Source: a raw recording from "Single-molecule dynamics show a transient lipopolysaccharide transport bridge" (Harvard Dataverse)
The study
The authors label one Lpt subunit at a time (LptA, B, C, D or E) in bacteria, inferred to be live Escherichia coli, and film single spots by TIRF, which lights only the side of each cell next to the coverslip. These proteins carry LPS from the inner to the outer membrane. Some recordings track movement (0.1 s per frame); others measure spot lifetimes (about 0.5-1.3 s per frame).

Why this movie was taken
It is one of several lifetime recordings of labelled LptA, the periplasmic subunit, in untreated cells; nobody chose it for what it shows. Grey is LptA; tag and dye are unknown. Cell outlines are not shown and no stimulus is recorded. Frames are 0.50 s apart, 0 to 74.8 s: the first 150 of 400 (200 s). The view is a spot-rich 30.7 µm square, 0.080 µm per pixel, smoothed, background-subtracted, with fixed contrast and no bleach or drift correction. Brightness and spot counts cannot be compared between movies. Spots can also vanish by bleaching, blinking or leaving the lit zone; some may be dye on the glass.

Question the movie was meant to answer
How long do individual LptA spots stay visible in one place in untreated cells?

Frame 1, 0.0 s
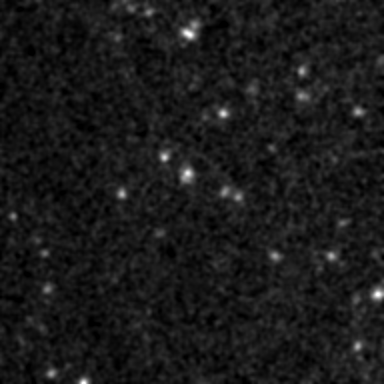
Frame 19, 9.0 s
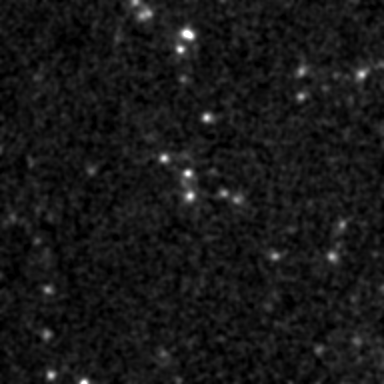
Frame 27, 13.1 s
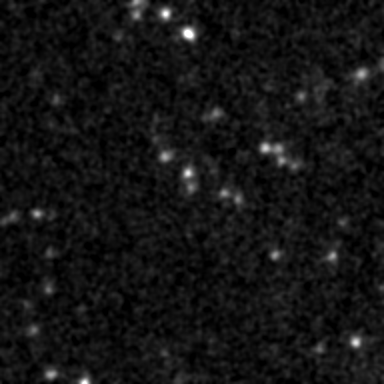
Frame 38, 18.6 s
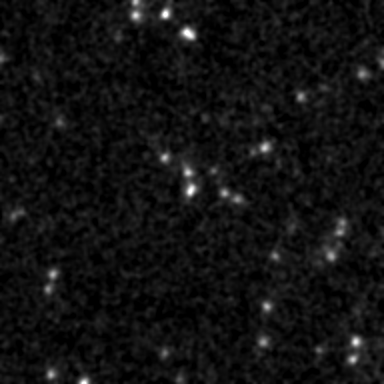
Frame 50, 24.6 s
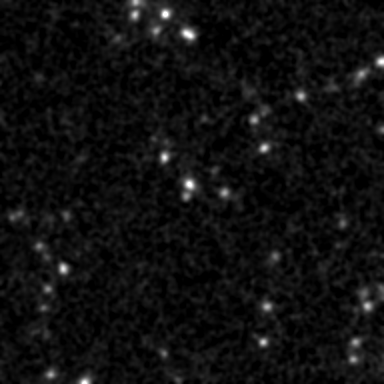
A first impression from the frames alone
A dim class of LptA spots outlasts almost all the bright ones. Seen: a faint compact spot beside the central group is detectable at one place, within about 0.1-0.2 µm, in nearly every displayed frame from 2.0 to 74.8 s (hard to see at 13.1 s, merged in a blob at 46.7 s). A second, left of the brightest upper spot, recurs at one place from 0 to 74.8 s, and a third above the centre from about 2 to 38 s. These stays exceed the longest in the notes (64 s), which followed bright spots only. Inference: LptA higher in the evanescent field is excited more weakly, so it would look dim and bleach more slowly. Its persistence would then be closer to true docking time, and bright-spot lifetimes would be biased short by bleaching. Alternatives are fixed camera pixels, autofluorescent specks, dirt on the glass, or repeated refilling of one site.

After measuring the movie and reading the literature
Faint lasting LptA spots are not special
Some faint, motionless spots do last through this 75-second film, but in three sister films of the same protein bright spots lasted to the end just as often (9 of 41 bright, 9 of 40 faint), so faintness does not mark a longer-docked LptA.

Untested first: no unlabelled cells, empty glass, cell outlines, laser-power series or stage shift are available, so no cause is shown.

The first reader picked three faint LptA spots that seemed to outlast bright ones and proposed that they sit higher in the evanescent field, bleach slowly and so report true docking. In the pixels, 1 of the 3 is a steady dim spot for the whole 74.8 s. B, at the left, is visible in 97% of frames, has PSF width and moves with the sample, so it is not a camera pixel. A roughly doubles in level after 40 s and nearly vanishes at frame 74, so it is more likely a site visited repeatedly. C is lost by frame 78.

In this movie 8 of 24 dim and 0 of 11 bright first-10-s spots reach the end, yet the median stays do not differ, and from frame 51 the counts are 8 of 21 and 4 of 11. In the three other LptA movies survival is equal, 9 of 40 dim and 9 of 41 bright, with a loss-rate ratio of 0.86 at the lower cut (p 0.60). Bleaching set by light dose alone would give about 0.3. Synthetic spots were recovered well, so a strong effect would have shown.

Against this reading: the LptB movie does show dim spots lasting longer (9 of 21 against 2 of 22, p 0.004; again from frame 51), LptA and LptB pooled give 0.57 (p 0.003), and one LptA movie leans that way late at one cut while another leans opposite. These cuts were exploratory. A weak excitation effect is not excluded.

What B is remains inference. Six of 11 steady dim survivors over six movies are isolated from moving signal, against 3 of 38 that are lost, but outside this movie the difference is weak (p 0.07), and B's surroundings are only moderately quiet (28th percentile). Glass-bound dye or a speck is about even odds.

Excerpting contributes. The clip is 150 of 400 frames, so stays are cut at both ends; the reader saw 44 stills, which hid A's dip and B's dropouts. Mean brightness falls from 26 to 6 with a quarter of all pixels clipped to zero, and noise falls from 5.0 to about 1.8, so faint spots are easier to see late. Bright spots near saturation have understated amplitudes. There is no projection in the movie; smoothing and 2x enlargement do not create persistence.

Nearest opened work is PMC5482060, on bleaching bias in dwell times. Nothing well supported is left as new for LptA.

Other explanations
1. Evanescent height, slower bleaching (about 12% as main cause of the trio). Predicts loss rate falling with brightness. Against: LptA x4 dim/bright loss-rate ratio 0.77 (p 0.23), where pure dose would give 0.28; cut at 25, 0.70 (p 0.12); the 3 other LptA movies 0.86 (p 0.60); without rebrightening 0.80 (p 0.44); on mobile ground 0.80 (p 0.50). Cohort from frame 51, cut 25: 1.32 main, 0.96, 1.33, 1.44 in the other LptA movies. For: main movie 0.45 (p 0.04, hypothesis-forming); LptB 0.35 (p 0.004), and 0.32 from frame 51; LptA and LptB pooled 0.57 (p 0.003; 0.62, p 0.06 without rebrightening); one LptA movie 0.36 from frame 51 at cut 40, though another gives 2.58. LptC: 2.36 (p 0.19), then 0.74. Cuts were exploratory and uncorrected. If undocking dominates loss, a weak effect is expected, so this is not excluded.
2. Fixed camera pixels: rejected for B and (374,254), about 2%; PSF width and sample drift. Not tested for (292,229).
3. Refilling of one site: likely for A (about 70%); unlikely for B, whose smoothed level never exceeds 1.11 times its start.
4. Blinking dim dye state: about 10%. B's two dropouts fit, but its flicker is near shot noise (sd 7.0, expected 6.4), so my earlier 'excess flicker' is withdrawn.
5. Detection artefact: unlikely. Synthetic spots of 12-90 units returned their loss rates within about 11%, with at most 1 false full-length stay per 78-106; the faintest on busy ground were lost early in 9 of 96.

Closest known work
PMC5482060 (opened, passages) is the nearest. Same: bleaching and acquisition interval bias single-molecule dwell times, and survival curves are bleach-corrected. Differs: nuclear receptors in mammalian cells; passages read do not sort lifetimes by brightness. Left as new: only a brightness-sorted lifetime effect, which the LptA data do not support.
PMC6536506 (opened, passages): single-step loss of HaloTag-TMR spots in E. coli. Differs: fixed cells, epifluorescence, no dwell times.
PMC13742822 (opened, no match to the search words): structure of LptB2FGC with the LptA homologue.
PMC10842706: source paper, could not be opened.

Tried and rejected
Free tracking with survival by brightness third made dim tracks look shorter in 5 of the 6 movies checked or printed in full, but a threshold tracker breaks dim tracks, so it was replaced by site traces checked with synthetic spots. 'Excess flicker' of B and 'off-cell' for (374,254) were in my first draft and failed a check. The spot at (30,160), appearing at about 7 s, follows drift poorly (slope 0.2) and is undecided. Camera pixels could not be compared between movies, because crop positions are unknown.

